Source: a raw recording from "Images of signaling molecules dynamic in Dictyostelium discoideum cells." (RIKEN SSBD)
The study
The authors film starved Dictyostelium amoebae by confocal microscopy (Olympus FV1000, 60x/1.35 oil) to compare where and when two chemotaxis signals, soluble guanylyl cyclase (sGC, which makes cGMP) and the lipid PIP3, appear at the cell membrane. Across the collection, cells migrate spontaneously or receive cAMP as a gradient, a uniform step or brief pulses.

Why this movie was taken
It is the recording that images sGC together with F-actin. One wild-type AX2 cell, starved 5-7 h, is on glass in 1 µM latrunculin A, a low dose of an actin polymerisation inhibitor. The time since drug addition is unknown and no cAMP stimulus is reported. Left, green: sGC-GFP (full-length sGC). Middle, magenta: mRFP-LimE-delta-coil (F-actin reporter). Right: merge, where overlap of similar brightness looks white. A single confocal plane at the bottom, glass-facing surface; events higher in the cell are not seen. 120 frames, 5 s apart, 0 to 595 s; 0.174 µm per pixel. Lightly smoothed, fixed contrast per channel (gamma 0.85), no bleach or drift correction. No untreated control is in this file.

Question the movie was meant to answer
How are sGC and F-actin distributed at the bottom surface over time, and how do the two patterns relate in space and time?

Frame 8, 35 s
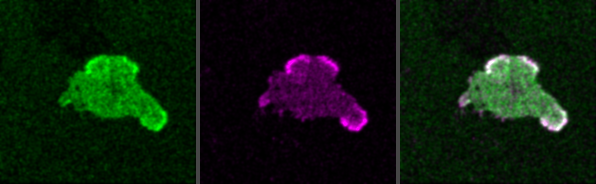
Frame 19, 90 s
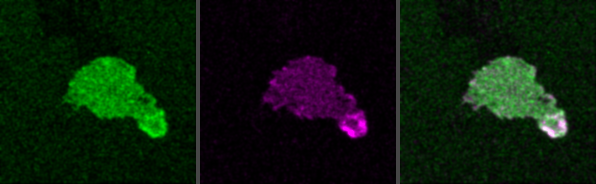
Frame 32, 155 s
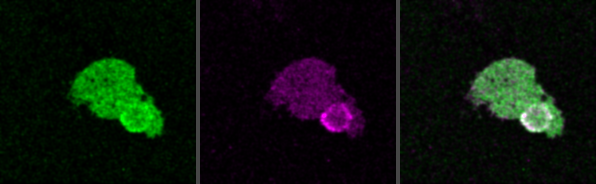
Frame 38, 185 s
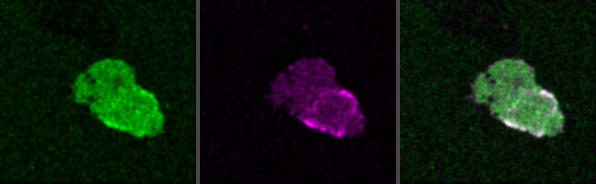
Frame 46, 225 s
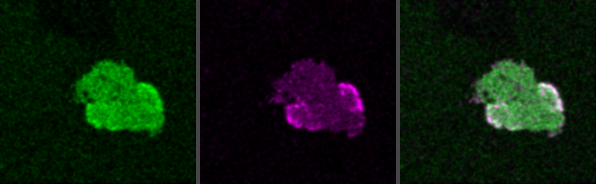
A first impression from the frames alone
Wide F-actin domains repeatedly go out in the middle and leave two free-edge arcs that can rebuild rings. Seen in frames: three times a widened LimE domain loses its central or body-facing border, LimE is left on separated free edges, and one or both arcs regain an inner border to form a new ring. sGC follows each step. There are also partial attempts: at 305-325 s a domain looks two-chambered before one chamber is dropped, and at 400 s two chambers are outlined briefly. Splitting may therefore be a size- or shape-dependent instability rather than a chance event. The number of surviving daughters varies (one after 35 s, two after 200 s and 395 s), so survival may be a separate rule. The broad domain at 565-595 s did not split in the recorded time, which argues against width alone. Mechanism (refractory middle, inhibitor or monomer shortage) is inference.

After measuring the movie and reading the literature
Basal F-actin rings grow, break and re-form
On the underside of one drug-treated amoeba, three growing actin-rimmed patches lost part of their rim and broke in two, and one or both pieces became rings again, as is already known for actin waves in this organism.

The tests that would settle the cause cannot be run: there is one cell, no Ras or PIP3 marker beside F-actin, no untreated control and no dose series. The size test that could be run came out against the claim. Before splitting, greatest diameters were 8.2-9.2, 9.5-11.7 and 10.4-12.3 um depending on threshold; six of seven other domains peaked at 7.1-9.8 um, overlapping the first split, and the last domain passed 12.6 um unsplit when the movie ended.

Three of three listed splits are in the pixels. In the first, the inner border of the upper lobe vanishes by frame 4, the middle of its free edge falls to body level by frame 8, the right arc dies, and the left arc closes and fades. In the second, a ring of about 55 um2 opens into two arcs that are rings by frames 44-46. The third departs from the description: the free edge goes dark at about frame 81 as a brief cross-wall outlines two chambers, and the body-facing border lasts slightly longer. So the stated motif fits two of three. Another ring lost its inner border and re-formed as one ring, and one daughter later faded.

Could imaging make this? It is a single confocal plane, lightly smoothed, with no projection or averaging over time known. Smoothing cannot create a gap several micrometres wide. Signal at body level in both colours, a footprint of 152-173 um2 throughout, and rim loss five frames before edge retreat in the third event argue against lift-off. A small dent in the first event remains possible, and cup closure above the plane is not seen.

sGC changes with LimE at zero lag in three of three events and does not lead; any delay is shorter than a frame and could reflect scan order. On one faint border sGC is within noise.

Sibling movies cannot test it; one shows an ordinary forking front.

The event is established. The nearest paper opened reports LimE-labelled basal waves that expand, split in two and fuse, as does a second. Macropinocytic cups mostly arise by splitting, and PIP3 patches persist in 1 uM latrunculin A. A model already ties splitting to total patch size. The best reading, inferred, is ordinary splitting of an excitable wave domain. What is left is that sGC goes with the pieces, in one cell, part of the overlap this movie was made to show. The source paper was not found.

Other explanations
(1) Strict size or length threshold. For: E2 and E3 were large. Against: E1 (8.2-9.2 um) overlaps non-splitters (up to 9.8 um) and the last domain passed 12.6 um unsplit; that domain is cut off by the end of the movie. About 5%.
(2) Local lift-off or focus loss. For: dark stripe in E1. Against: body-level signal in E2/E3, steady footprint, rim loss before edge retreat in E3. No membrane marker or TIRF. About 5% overall, 15% for a part in E1.
(3) Contact of the expanding rim with the cell edge triggers the break. For: E1, E2 and the frame 53-61 reset. Against: E3 splits after long edge contact. Compatible with the main explanation; about 30% as a trigger, untested.
(4) Cup closure above the plane rather than splitting: one plane cannot exclude it; about 10%.
(5) Independent domains arising side by side: not supported, pieces are continuous with the parent at 5 s sampling.
Rivals 3 and 4 can overlap with the main explanation, so the figures need not sum to 100%.

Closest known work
Nearest: PMC3199247 (opened): LimE-labelled basal waves "expand, split into two, or fuse ... as they do in wild-type cells"; centre loses actin leaving a ring; compared with split pseudopods. Same: organism, probe, structure, splitting. Differs: mostly recovery after 5 uM latrunculin washout, no sGC.
PMC2851664 (opened): waves "can fuse or they may split into two". No sGC, no size rule.
PMC5154761 (opened): 62% of 152 macropinocytic cups arise by splitting, including division in the middle and abortive fragmentation; patches persist in 1 uM latrunculin A; basal waves share the rim structure. Vegetative cells, no sGC.
PMC8560551 (opened): model where total patch size switches excitability and breaks the front; likens this to ventral waves. The size-instability idea is already proposed.
PMC7616836 (opened): cups split, fuse, fade. PMC6799977 (opened): model, larger area lets a new wave destabilise the front; cell scale. PMC7614961 (opened): splitting graded and excluded from measurements.
Left as new: only that sGC-GFP goes with the pieces, in one cell, and not found in print only because the source paper could not be read.

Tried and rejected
Size threshold: came out against the claim. My own 10-11 um reading: an ellipse-axis artefact of crescents, withdrawn. Lift-off: not supported in E2/E3. sGC going out before LimE: no lead in 3 of 3. sGC marking every border: within noise on E2's inner border. Repeat in sibling movies: not testable. A fixed ROI on the late domain's inner border mostly missed it; the image sheet was used. Areas are unreliable when a ring is open, and threshold changes E1 and E2 values. Not run, not possible here: split probability over many domains, Ras/PIP3 with LimE, TIRF, latrunculin dose.

